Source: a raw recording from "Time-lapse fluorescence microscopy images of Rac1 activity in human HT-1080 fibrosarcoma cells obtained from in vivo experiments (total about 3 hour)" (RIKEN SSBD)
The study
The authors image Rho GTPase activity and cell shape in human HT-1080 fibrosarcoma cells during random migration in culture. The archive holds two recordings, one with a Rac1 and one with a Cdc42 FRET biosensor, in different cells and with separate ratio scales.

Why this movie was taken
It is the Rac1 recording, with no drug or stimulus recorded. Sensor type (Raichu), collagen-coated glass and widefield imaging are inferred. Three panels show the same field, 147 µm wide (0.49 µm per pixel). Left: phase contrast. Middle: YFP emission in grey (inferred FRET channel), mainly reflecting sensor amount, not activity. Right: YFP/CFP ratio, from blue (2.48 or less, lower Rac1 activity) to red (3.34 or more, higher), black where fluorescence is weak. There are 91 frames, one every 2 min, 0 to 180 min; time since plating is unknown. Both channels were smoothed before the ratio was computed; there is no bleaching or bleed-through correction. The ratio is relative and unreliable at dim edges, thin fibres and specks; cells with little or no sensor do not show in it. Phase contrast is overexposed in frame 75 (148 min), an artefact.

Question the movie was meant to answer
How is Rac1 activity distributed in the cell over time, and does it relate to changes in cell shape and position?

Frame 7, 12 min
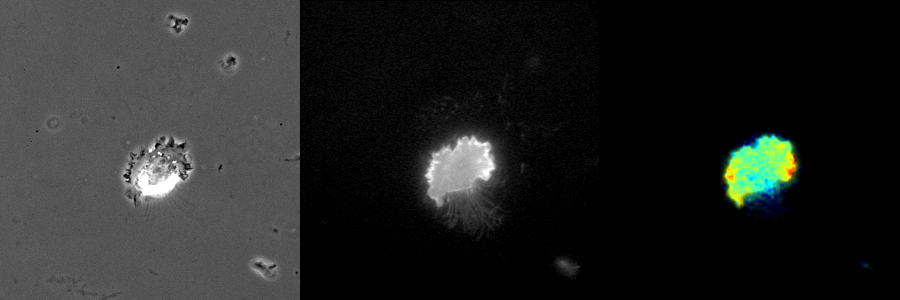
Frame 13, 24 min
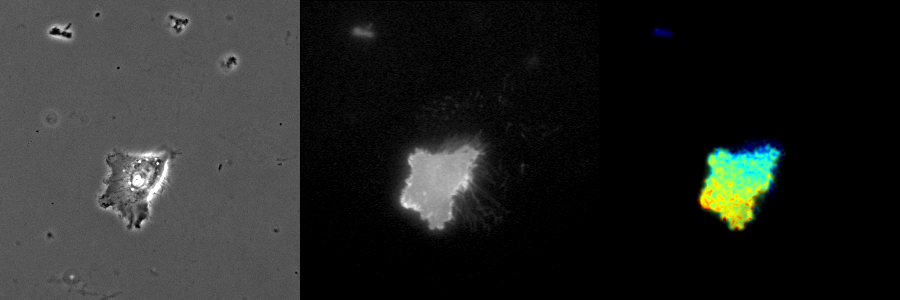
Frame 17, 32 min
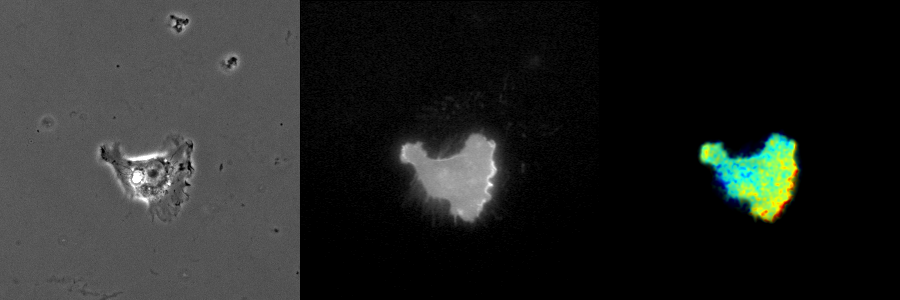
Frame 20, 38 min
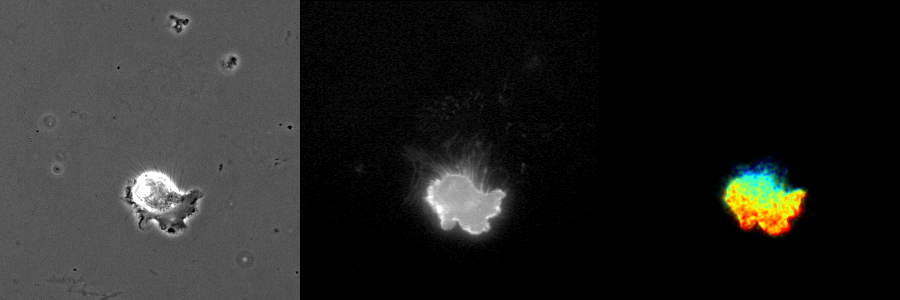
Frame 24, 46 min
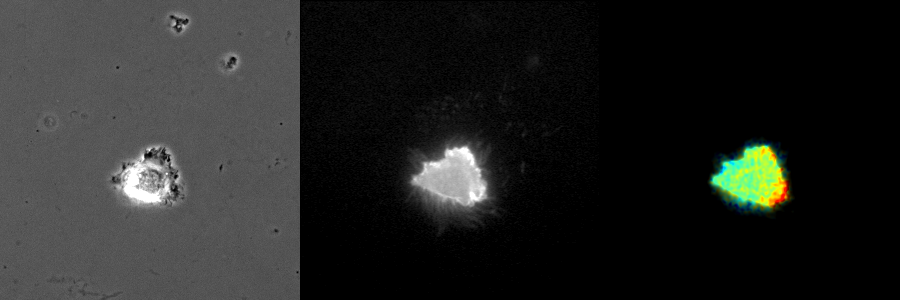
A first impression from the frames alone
Rac1 is lost before large collapses but often rises only after protrusion has begun. Seen in frames: at several failing ends the ratio fell while the end was still extended, and a recoil of 10-25 µm came one or two frames later (6-10, 56-60, 66-72, 118-122, 124-128, 140-148 and 170-174 min). Many new lobes (26-32, 56-60, 174-178 min) pushed out at low-to-intermediate ratio and reached peak activity only afterwards. A single average lag, with Rac1 following edge motion, hides this asymmetry. Inference: Rac1 loss may mark a stalled, weakly anchored state that holds until adhesions fail under tension, so collapse would be a delayed mechanical event and not a direct readout of Rac1. Stall and loss share a 2-min step, so their order is unknown.

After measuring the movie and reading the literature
Rac1 signal fades before cell arms snap back
In one crawling cancer cell, the signal from Rac1, a switch protein that promotes outward growth, fell at the tip of an arm in the two minutes before all 22 large snap-backs, but 13 of the 22 arms were already slipping and the signal also usually rose before new arms grew.

This cell repeatedly throws out lobes and loses them. The reader proposed that Rac1 is lost before collapse but rises only after protrusion starts. The second part, and so the asymmetry, came out against: the ratio had already risen in the step before 30 of 35 measurable protrusions, and for retractions of matched size, or static tips, the share of the change done beforehand was indistinguishable. Only the largest recoils looked earlier, and not when limited to nine static tips. Wide intervals leave room for a modest difference.

The first part holds. I recovered the ratio from its colours, outlined the cell and left out the outer micrometre. Twenty-two times the cell lost an end by 10-22 µm within one 2-min step, and in all 22 the tip ratio fell in the step before, from 0.07 above the cell mean to 0.09 below over 6 min. Over the whole doomed area it fell in 21. Of static tips with a large drop, 12 of 21 recoiled in the next step and 17 within 6 min; without a drop, 1 and 25 of 86. Along ordinary edges the link is looser: about a third of losses were not followed by recoil within 6 min.

Could the imaging have made this? The signal is a smoothed widefield sum read from colours, and ends dim before recoil. But at unchanged brightness a drop still raised recoil from 4% to 23%, deeper edge exclusion changes nothing, the ratio improves prediction beyond motion and brightness (0.79 to 0.87), and drift is below 1 µm. Raw channels and bleed-through could not be checked.

"While still extended" needs narrowing: 13 of 22 tips had already slid back at least 2 µm in the same step; nine had barely moved. Over all edges the ratio still correlates best just after motion. So Rac1 loss precedes the fast recoil, not clearly the start of retraction.

The cause is untested. Adhesion failure under tension needs adhesion, tension or RhoA markers, faster sampling and local Rac1 inhibition. I favour the simpler account: Rac1 shuts off as a lobe switches to retraction, slipping begins, and recoil follows.

The source could not be read. Its group reports edge motion first on average, and edge motion following the rate of change of Rac1. The nearest papers show edge Rac1 switching off in retraction but staying on in stalls, and Rac1 rising before protrusion, with its inhibition lengthening retraction. What remains new is a forewarning of sudden spontaneous recoil, in one cell, without replicate.

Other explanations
1. Reader's model: Rac1 loss marks a weakly anchored stall, later broken by tension. For: 9 of 22 tips nearly still while the ratio fell; sudden 10-22 µm recoils with fibres left behind; of 33 static tips with a moderate drop, only 4 recoiled in the next step but 28 within 6 min, as a short hold would give. Against: 13 of 22 were slipping; after large drops 12 of 21 static tips recoiled at once. The needed tests (adhesion, tension, RhoA, seconds-scale sampling, local Rac1 inhibition) cannot be run here. About 0.2.

2. Retraction first, Rac1 loss as its consequence. For: over all edges the correlation is strongest just after motion (0.62, against 0.35 just before); the lab reports this order on average; most tips slipped in the same step. Against: static tips and prediction beyond motion. About 0.1 as a full account.

3. Image artefact. The ratio is an in-depth widefield sum, smoothed (sigma 0.6 µm) and read from 8-bit colours; thin ends could bias it. For: ratio and brightness correlate weakly (0.27); ends dim before recoil. Against: at unchanged brightness a drop gives P(recoil) 0.23 against 0.044; survives 2-µm exclusion; adds to brightness; drift is small. No bleed-through or bleaching correction; raw channels unavailable. About 0.05.

4. For the asymmetry only: an effect of recoil size and of comparing with different cell material after recoil. Supported: the difference disappears with size matching or static tips, though wide intervals cannot exclude a modest one.

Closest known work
Nearest: PMC4766498 and PMC8942371. All below were opened, in passages rather than in full.

PMC4766498 (Martin 2016): REF52 fibroblasts, PDGF or Y-27632 pulses, states separated, edge velocity at 2-min steps. Same: Rac1 rises in protrusion and edge Rac1 switches off in retraction. Differs: Rac1 stays ON during stalling; drug-driven retraction over minutes, not sudden spontaneous recoil.

PMC8942371 (Hu 2022): Rac1, RhoA and traction aligned to separate events. Same: Rac1 rise before protrusion onset, as in 30 of 35 here; inhibiting Rac1 before peak retraction makes retraction faster and longer. Differs: micrometre/second scale; Rac1 rises during retraction.

PMC4669460 (Yamao 2015): same cell line and sensor type. Same: Rac1 history predicts edge motion, mainly through its rate of change, which fits the drop predicting better than the level. Differs: one response for both directions; no collapse class.

PMC2573959 (Tsukada 2008): HT-1080, morphology first on average; event types pooled.

PMC10724141 (Nanda 2023): pooled correlations blur protrusion and retraction; Rac coupled to protrusion with little delay, Rho later.

PMC7380942 (2020): low Rac1, high RhoA held at the rear until it retracts.

Left as new: the local drop as a forewarning of sudden, spontaneous 10-22 µm recoil, in one cell.

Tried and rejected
- Asymmetry between onset and failure: present with boundary tracking for fast recoil, lost with slower, size-matched or static tips.
- "Rac1 rises only after protrusion begins": against, ratio rose before 30 of 35.
- Same-zone null: 0-8 matched times per event, too few; replaced by 295 control tips.
- First "prior retreat" measure saturated at 5.7 µm; replaced by a strip along the recoil axis.
- Brightness and edge artefacts: not sufficient.
- Absolute level as warning: weak, AUC 0.65.
- Ratio gives little help in predicting protrusion: 0.729 to 0.754, or 0.628 to 0.701 for static edges.

